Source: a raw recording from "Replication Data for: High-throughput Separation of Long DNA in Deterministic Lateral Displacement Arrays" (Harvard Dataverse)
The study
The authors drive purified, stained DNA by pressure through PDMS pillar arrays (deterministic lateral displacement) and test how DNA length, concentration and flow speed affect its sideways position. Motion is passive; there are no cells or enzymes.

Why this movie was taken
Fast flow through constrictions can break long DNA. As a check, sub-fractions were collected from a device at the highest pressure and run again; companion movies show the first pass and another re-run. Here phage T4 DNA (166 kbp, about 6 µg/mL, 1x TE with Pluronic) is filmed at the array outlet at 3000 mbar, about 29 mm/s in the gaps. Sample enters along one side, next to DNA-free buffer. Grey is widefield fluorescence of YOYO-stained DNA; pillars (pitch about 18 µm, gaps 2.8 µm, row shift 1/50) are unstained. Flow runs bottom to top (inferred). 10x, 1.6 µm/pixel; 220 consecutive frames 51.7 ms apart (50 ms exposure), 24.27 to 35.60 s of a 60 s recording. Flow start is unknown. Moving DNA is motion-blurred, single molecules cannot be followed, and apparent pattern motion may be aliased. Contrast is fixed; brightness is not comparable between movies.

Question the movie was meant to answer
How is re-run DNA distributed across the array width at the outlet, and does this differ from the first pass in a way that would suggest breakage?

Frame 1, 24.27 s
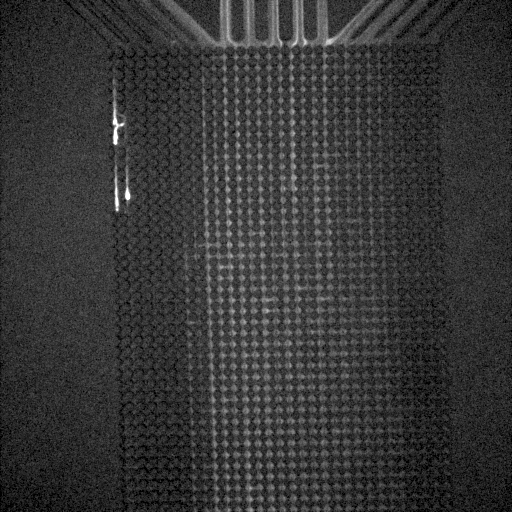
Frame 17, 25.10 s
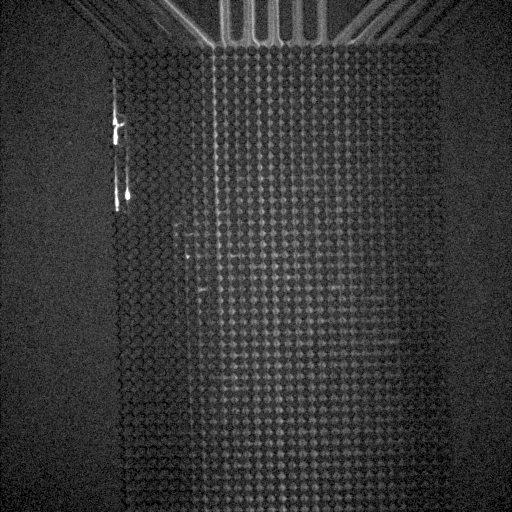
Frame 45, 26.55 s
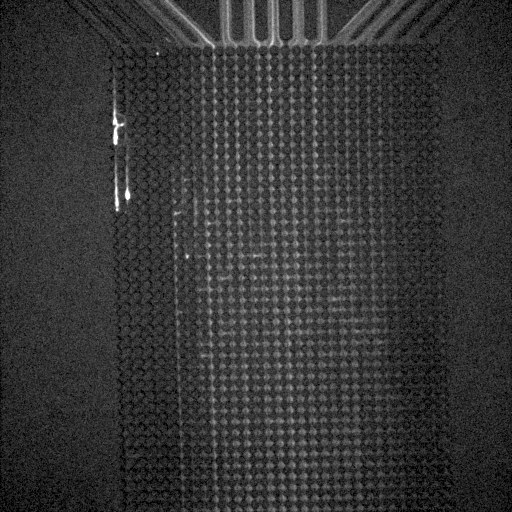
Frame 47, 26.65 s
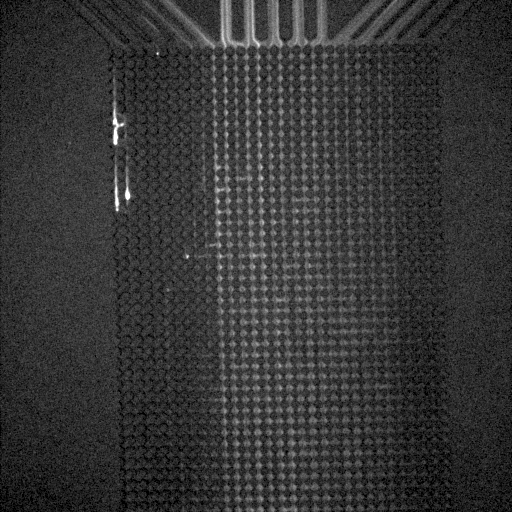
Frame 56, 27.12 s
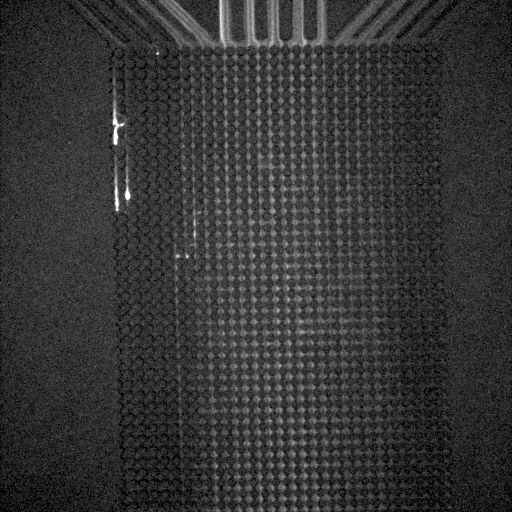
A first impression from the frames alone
DNA steps sideways in one preferred band of rows, which a perfect array should not have. Seen: short transverse bars, lane ends and lane restarts recur around mid-array in nearly all sampled exposures, while the rows nearest the outlets show mostly straight lanes. Known: every row of an ideal deterministic lateral displacement array is equivalent to the next apart from a 1/50 shift. Ordinary zigzag motion therefore has no preferred row, unless molecules keep a common phase from the inlet or the array has a real discontinuity. Inference: the notes' zigzag reading explains a one-column step but not the fixed rows. If a common phase survives, bands should repeat every 50 rows (about 0.9 mm), so a field of about 42 rows would show about one. A mask stitch, a pillar defect line or an outlet end effect would also fix the rows.

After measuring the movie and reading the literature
DNA sidestep band near an unshifted array end
DNA in this sorting chip does hop sideways more often in one stretch of pillar rows on one side of the stream, but the chip's last 10 or so rows turn out not to be shifted like the others, and the stretch lies in different rows in each of three recordings, for a reason that remains untested.

The cause of the band is untested: flow was not measured, and the 50-row repeat that a shared zigzag phase predicts does not fit in a field of about 41 rows.

In deterministic lateral displacement each pillar row is offset slightly from the last. Molecules not bumped along follow the flow and slip sideways one column about every 50 rows. If all rows are equivalent and molecules arrive at all phases, slips should have no preferred row. The first reader saw them concentrated mid-array.

That is partly right. Of 2435 bright excursions in the transverse gaps, 1578 fall in 12 of about 41 rows; the same test on pillars gives 17. The rows are the same in each third of the recording. With local brightness corrected, however, a peak is resolved in only 3 of 5 column blocks, and one of those peaks further upstream. The band is mainly a feature of the displaced, left side, not of most columns.

The rows are not equivalent. Column tilt, close to 1/50 upstream, falls to about zero in the last 9-12 rows: a kink improves the fit in 11 of 11 column blocks over three movies, with the outlet side within 0.0035 pitch per row of zero in 10 of 11. It follows the outlet rather than the camera and is present where DNA is sparse, so I take it as a real, probably designed, feature. The first reader listed a discontinuity as a possible cause.

The kink does not explain the band in general. Bars begin near it in the main movie only. In the first pass they are strongest in the unshifted rows, 0-8 from the outlet edge; in re-run 2.2 they peak 20-28 rows from it. This goes against the simple idea that stepping stops when the shift stops. I favour a run-specific cross-flow near the array end (about 40%), since steps inside unshifted rows need sideways flow, and stuck material lies beside the main band. Debris is absent in the first pass, and a phase shared from the inlet remains open (about 30%); lane positions did not decide.

Could processing produce this? Events and covariances come from individual frames, not projections; smoothing is 0.5 px. The kink comes from time-averaged images, where static pillars are safe; lens distortion would stay with the camera. Only 11.3 s of 60 s per movie is available, so stability beyond that is unknown, as is whether the three runs used the same device.

The nearest paper opened, PMC10603618, already notes boundary-induced lateral flow. What is left is a local warning: profiles taken within 30 rows of this outlet include unshifted rows.

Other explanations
Common zigzag phase kept from the inlet (about 30%): predicts a repeat every 50 rows, untestable in a field of about 41 rows. Lane centroids in the gap do move with row, main from about 0.50-0.53 upstream to 0.52-0.58 near and past the band, first pass from about 0.50 to 0.43-0.47; the directions are opposite and the shifts small, so this neither supports nor excludes it. The band row differs between runs, which counts against a phase fixed by the device alone, though size, load or a different device could move it.
Mask stitch or pillar defect line as sole cause (under 5%): the kink exists but the band sits at it in 1 of 3 movies at most.
Camera-fixed illumination, focus or display artefact: under 5% for the left-side peak, which survives local normalisation and lies at different camera heights between movies. It probably does contribute to the raw-count peak in columns -2..8.
Viscoelastic instability as contributor (about 10%): the published waves travel; here the row distribution is stable over three thirds.
Remaining 15%: mixtures or causes not considered.

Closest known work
Nearest opened: PMC10603618 (passages), which states that pillar array and device boundaries may introduce a lateral flow component, partly corrected by boundary structures. Same: array geometry and edges produce sideways flow. Different: its own data are travelling waves in triangular-pillar arrays. Left as new: only the measured unshifted end section in this device and a steady, run-dependent band of sideways steps near it.
PMC9611613 (opened, passages): same dataset; fluctuating streams, no stationary row band in the text read.
PMC11506467 (opened, passages): side-wall correction in DLD for cells; not the array end.
PMC10893274 (opened, passages): DNA waves in quadratic and hexagonal arrays; calls a quadratic array DLD with infinite period, like the end section here; no outlet band in the passages read.
PMC6915452 (opened, passages): DLD segments of different tilt; no stepping band at junctions in the passages read.
PMC5955588 (abstract only): pressure balance at DLD outlets is critical when modules are in series.

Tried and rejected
First Fourier lattice fit gave inconsistent column tilts; replaced by detected pillars. A mean-image ratio of transverse to longitudinal gap brightness was unreliable where DNA is sparse. Events divided by interstice events rest on too few interstice events (2-29 per bin) and were not used. Raw counts alone overstated how many columns carry the band; bootstrap on normalised covariance narrowed it. Lane-centroid test of phase was inconclusive. Re-run 2.2 columns -9..-5 carry too little DNA to test by covariance. Debris as sole cause not supported: first pass has none comparable.

